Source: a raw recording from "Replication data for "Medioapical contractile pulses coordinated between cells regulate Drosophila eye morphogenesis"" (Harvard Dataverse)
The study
The authors film F-actin and myosin II in the developing Drosophila eye (retina) and study the medioapical network, the actomyosin across the middle of a cell's apical surface, in eye shape formation. The deposit also holds control and Rho1-overexpression movies.

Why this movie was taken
It is one of two deposited eyes (eye 1) in which a laser was aimed at the medioapical network of a tertiary lattice cell. Cutting a network is a common way to probe the forces it carries. One merged confocal panel: magenta is the EGFP channel, probably Utr-GFP (F-actin); green is the mCherry channel, probably Sqh-mCherry (myosin II). Both fusions are inferred from other files in the deposit. There are 180 frames about 1 s apart, 0 to 180 s; the laser was set to fire after scan 5, so roughly 5 s in. Scale 0.085 µm per pixel; no clock, scale bar or target mark is visible in the frames shown. A 1 pixel blur and one fixed linear contrast per channel were applied, so brightness cannot be compared with other movies. The black border is in the deposited file. Developmental age and any projection are not stated.

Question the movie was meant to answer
What happens to the targeted cell, its neighbours and the two markers after the medioapical network is ablated?

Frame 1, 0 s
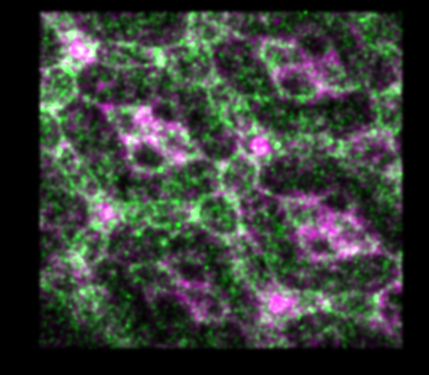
The Drosophila retina is a packed epithelium whose repeating units, the ommatidia, each have four cone cells ringed by two large primary pigment cells, while secondary and tertiary pigment cells and bristle groups form the shared lattice between them. Four ommatidial centres appear here as F-actin-rich clusters, probably cone cells, surrounded by broader, dimmer areas that are probably primary cells. The compact, F-actin-rich spots in the lattice are probably bristle groups.

Each lattice cell can carry actomyosin in two places: along its junctions, and as a medioapical network across its apical surface, which is known to pulse in the pupal eye (PMC12848579). In other epithelia, myosin II pulls on such networks, which transmit force to the junctions and shrink or hold the cell's apical area. Laser cutting tests this: if the network is under tension, its remnants should recoil and the cell's apex should probably widen within seconds, perhaps before the network is rebuilt.

The tissue is still uncut. Between the ommatidia, small rounded lattice cells are outlined by myosin II and F-actin together, and myosin speckles lie across their apices, consistent with a medioapical network. Myosin is relatively more prominent in the lattice, and F-actin in the ommatidial cores. A single frame cannot show tension or pulsing, nor which tertiary cell will be hit.

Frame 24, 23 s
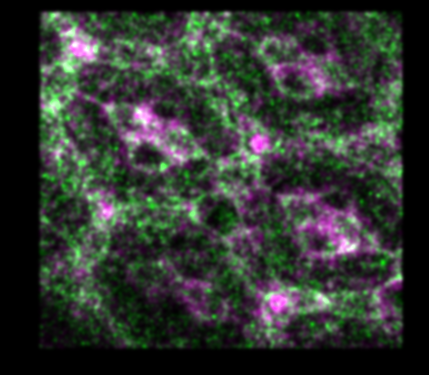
The laser has probably hit the lattice cell where three ommatidia meet, a position that fits a tertiary cell. At 4 s its apex still carries myosin speckles inside a myosin and F-actin outline; in the scan at 5 s the apex has lost about half its F-actin and a third of its myosin. The loss then continues more slowly, so that by 23 s about three quarters of the F-actin and nearly two thirds of the myosin are gone. Myosin disappears first from the half of the apex facing the lattice edge toward a second, farther bristle group, and fades more gradually from the other half. A sudden hit followed by spreading loss fits local destruction of the medioapical network and then its collapse, although bleaching of both fusions, with mixing inside the cell, could look the same.

The cell's apex begins to widen. Its outline encloses about 10.6 µm² before the cut and about 12 µm² by 23 s, with 5 to 8% of the gain in the first few seconds. That early step could be a small recoil, but the whole field also dims slightly at the cut, so a focus change may contribute. Myosin on most of the rim falls by about a quarter, yet the outline remains traceable. No network has visibly re-formed, and loss of the cortex appears confined to one cell.

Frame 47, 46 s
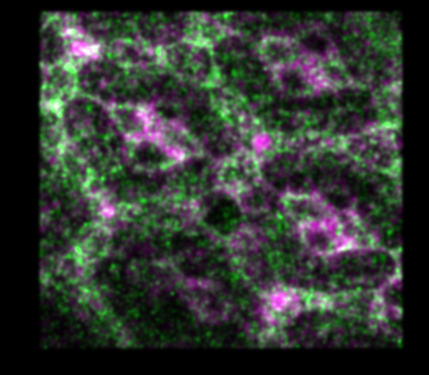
The targeted cell has still not rebuilt its medioapical network about 40 s after the probable cut, and what was left of it keeps disappearing. From 23 to 46 s apical F-actin falls further, to roughly a sixth of its starting level, and the myosin that had lingered on one side fades toward the low level of the other. No foci gather at the centre or sweep in from the junctions. In Xenopus epithelia, bleached medial-apical actin largely recovers (PMC6424563), so lasting loss makes simple local bleaching less likely. Bleaching of the cell's whole tagged pool, or a dying cell, could still look like this.

The cell's apex continues to widen, from about 12 to 13 µm², now roughly a fifth above its area before the cut, and the F-actin-free zone inside it spreads toward the rim. The gradual pace suggests an apex yielding to its neighbours, though swelling is possible. The lattice cell toward the nearest bristle group keeps its actomyosin outline and apical speckles while its own apex becomes slightly smaller; a similar rounded lattice cell far from the cut hardly changes. Myosin foci brighten and fade in lattice farther away, perhaps through pulsing, with no clear link to the cut.

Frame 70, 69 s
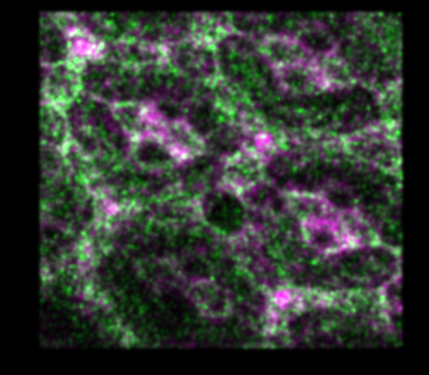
The targeted cell's apex keeps widening slowly, as expected if its lost medioapical network had been resisting stretch. Between 46 and 69 s its outline grows by about 7%, to almost a third above the area before the cut, continuing a rise that began at the cut with no sudden jump. Most of this is slower than the elastic opening seen elsewhere, such as about 3 µm in 18 s after medial-apical cuts in Xenopus (PMC6424563). It probably reflects viscous relaxation, with neighbours pulling on an apex that no longer contracts, but swelling of a damaged cell could look similar.

The apex remains almost free of F-actin. Its myosin is now weak and even from side to side, so no network has visibly re-formed after about a minute.

The border with the lattice cell toward the nearest bristle group gains F-actin, about a fifth more than at 46 s, while that neighbour's apex stays rounded and speckled but slightly smaller. The neighbour may be contracting against a weakened partner, or being compressed by it. Along the lattice edge toward the second, farther bristle group, myosin dims during the same interval; ordinary turnover or a focus change could explain this. The cone cell clusters hold their arrangement.

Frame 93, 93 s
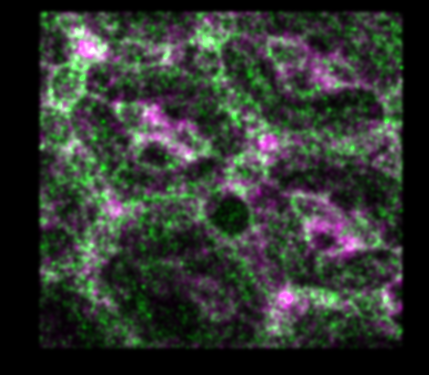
The targeted cell's apex is still being stretched, or is still swelling, although the F-actin-free zone inside it has almost stopped spreading. From 69 to 93 s that zone stays nearly round and enlarges by only about 5%, while the myosin outline around it grows from about 14 to 14.7 µm², close to 40% above its area before the cut. The two measures can separate if the cell or its neighbours keep some F-actin just inside or along the rim. A slow sideways shift is shared by the whole tissue and does not account for the growth, because the distances between bristle groups barely change.

The cell has still not rebuilt its medioapical network. Its apex holds weak, even myosin, probably a cytoplasmic pool, with almost no F-actin and no foci. Repair by this cell therefore looks slow or absent some 90 s after the probable cut. No ring closes inward as in wound repair. Instead F-actin stays concentrated at one part of the rim, the border with the lattice cell toward the nearest bristle group.

That neighbour keeps its actomyosin, but its apex is now around 15% smaller than at the start, whereas a distant rounded lattice cell has changed by only about 5%. The neighbour thus seems to give up area as the targeted cell gains it.

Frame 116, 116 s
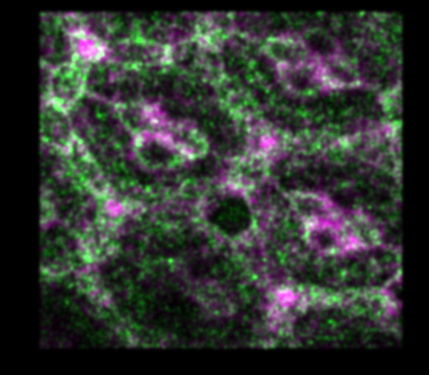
The targeted cell's apex does not contract and is still widening slowly: from 93 to 116 s its outline gains about another 5%, reaching nearly one and a half times its area before the cut. The rate is lower than in the first minute, as expected for an apex approaching a balance between its neighbours' pull and the resistance left at its rim. The F-actin-free zone inside hardly enlarges and becomes only slightly less round. Nearly two minutes after the probable cut, no myosin foci or F-actin meshwork have appeared, and no ring is closing in. Lasting damage to the cell, or loss of its usable actomyosin pool, is becoming likelier than a brief network break.

The lattice cell toward the nearest bristle group continues to lose apical area, and its outline is becoming harder to separate from the F-actin-rich border it shares with the targeted cell. Along the lattice edge toward the second, farther bristle group, myosin remains at the low level it reached earlier, about a third below its starting brightness, partly because the whole field has dimmed. Normal myosin turnover or a slight tilt could produce this, so it is not clearly a response to the cut. A cone cell outline sharpens in one ombmatidium meanwhile, which shows how focus alone can change such borders.

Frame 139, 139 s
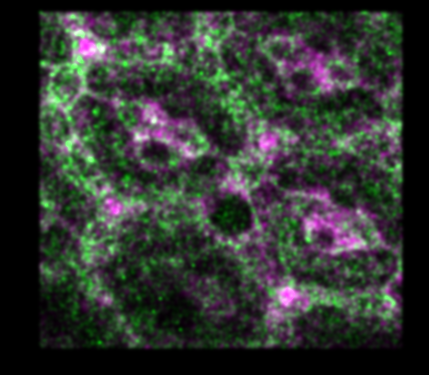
The targeted cell's apex is still yielding, but only slowly: its outline gains about 4% from 116 to 139 s, to a little over one and a half times its area before the cut, and shows no contraction. The F-actin-free zone inside stays nearly the same size and almost round. Myosin inside remains weak and diffuse, F-actin is nearly absent, and a single myosin speck at 127 s does not persist. More than two minutes after the probable cut, the cell has therefore not begun visible network assembly.

F-actin at the border with the lattice cell toward the nearest bristle group is now about a third above its level before the cut, the strongest part of the rim. This is a one-sided accumulation, unlike the closing ring of wound repair. Because that neighbour's apex is also smaller than at the start, the neighbour may be contracting and concentrating its own actin there, or simply being compressed. F-actin left on the targeted cell's side of the junction is another possibility.

Along the lattice edge toward the second, farther bristle group, myosin starts to rise again after its dip, so the dimming there was reversible. A distant rounded lattice cell keeps a continuous outline and nearly constant area, which argues against a focus change large enough to mimic the targeted cell's widening.

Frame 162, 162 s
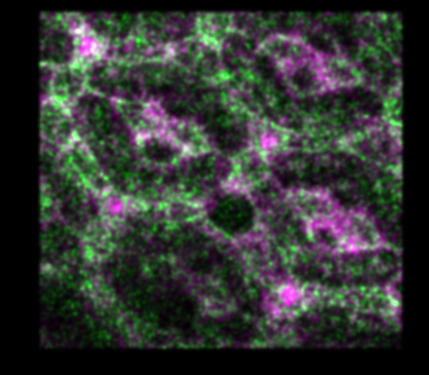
The targeted cell has still not rebuilt its medioapical network, and its interior now yields unevenly to its surroundings. From about 141 to 150 s the nearly round F-actin-free zone becomes oblong along the lattice edge leading to the second, farther bristle group: its length exceeds its width by about 20% at 162 s, against less than 10% at 139 s. Its area hardly changes. The whole apex, as outlined by myosin, grows by only about 3% and keeps its overall proportions, so the new elongation lies mainly in how F-actin is distributed inside the rim. Myosin inside stays weak and diffuse, with almost no F-actin.

Along that same edge, myosin brightens over the same interval, by about a fifth, and the lattice cell's borders stand out where they meet the targeted cell near a corner. Renewed contractility in that lattice cell could be pulling on the corner, since myosin dims rather than brightens in a distant rounded lattice cell. The timing is only a correlation, however, and ordinary pulsing or a local tilt could give the same picture.

The lattice cell toward the nearest bristle group remains small, with F-actin still concentrated at its border with the targeted cell.

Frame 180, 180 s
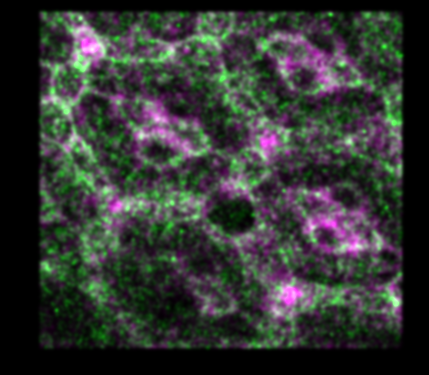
The targeted cell ends the movie without a rebuilt medioapical network: nearly three minutes after the probable cut, its apex holds only weak, diffuse myosin and almost no F-actin. Its outline encloses about 17 µm², some 60% more than before the cut, and has almost stopped growing between 162 and 180 s. The F-actin-free zone keeps lengthening along the lattice edge toward the second, farther bristle group, until it is about a third longer than wide, so this uneven shape is a lasting change.

Myosin along that edge continues to brighten and ends close to its level before the cut, with both borders still present. This keeps alive the idea that the lattice cell there is pulling on the corner, but no force is measured. The lattice cell toward the nearest bristle group remains clearly smaller than at the start, and F-actin stays concentrated at its border with the targeted cell. No closing ring has formed around the rim.

Overall, the movie shows lasting loss of the network in one cell and a slow, substantial widening of that cell's apex, at least partly at the expense of a neighbour. It does not separate release of tension from general damage or swelling of this cell.

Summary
In the fly retina, lattice pigment cells surround ommatidia built of cone cells and primary cells. Each lattice cell can carry actomyosin at its junctions and as a medioapical network, which in other epithelia pulls on junctions and limits apical area. At 0 to 4 s the probable tertiary cell, lying where three ommatidia meet, had a myosin and F-actin outline and apical myosin speckles. At 5 s it abruptly lost about half its apical F-actin and a third of its myosin, and the rest faded over the next 40 to 60 s. Its apex widened from the cut onward, fastest at first: about 10.6 µm² before, 12 at 23 s, 13 at 46 s, 14.7 at 93 s and 17 at 180 s, a gain of roughly 60%. The lattice cell toward the nearest bristle group became smaller, and F-actin built up at the border between them. No network had re-formed by 180 s. The tissue otherwise kept its arrangement.

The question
The movie answers much of this. The targeted cell lost its apical network within one scan and did not rebuild it in three minutes. Its apex widened slowly, while a rounded lattice cell far from the cut and the spacing of the bristle groups hardly changed, so drift or a general focus change is an unlikely cause. This fits a network that had been holding the apex against its neighbours. The mechanical reading is still limited: only 5 to 8% of the gain came in the first few seconds, when the whole field also dimmed slightly, so fast elastic recoil is not clearly shown. Swelling or death of the damaged cell could also widen it. The second ablated eye shows the same abrupt, unrecovered loss of F-actin and an enlarging empty zone. In the control movie, F-actin at three uncut lattice positions fluctuated by up to about a third but showed no such lasting loss. Network cutting, bleaching of the cell's tagged pool and general damage remain unseparated.

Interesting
1. The loss had two steps, sudden at 5 s and then gradual, and myosin lingered longest on one side of the apex (5 to about 60 s). The remaining network may have collapsed after losing its anchorage, or bleached and intact molecules may have mixed. The pattern is clear, its cause uncertain. Low-power bleaching of the same area and a viability dye would test this.

2. The lattice cell toward the nearest bristle group shrank as the targeted cell widened, by about 15% at 93 s and probably about a third by the end, when its outline is harder to trace. F-actin at their border rose by about a third over its level before the cut. The neighbour may contract unopposed, or be compressed. I am fairly sure of the shrinkage and accumulation, but not of which cell owns the F-actin. Mosaic labelling, with a junction marker, would show this.

3. The F-actin-free zone elongated along one lattice edge (about 141 to 180 s) while myosin on that edge recovered from an earlier dip. Contraction there may pull on the weakened apex. The change in shape is clear, the link only a correlation. Repeated ablations with a membrane marker and z-stacks, plus cuts of that edge, would test it.

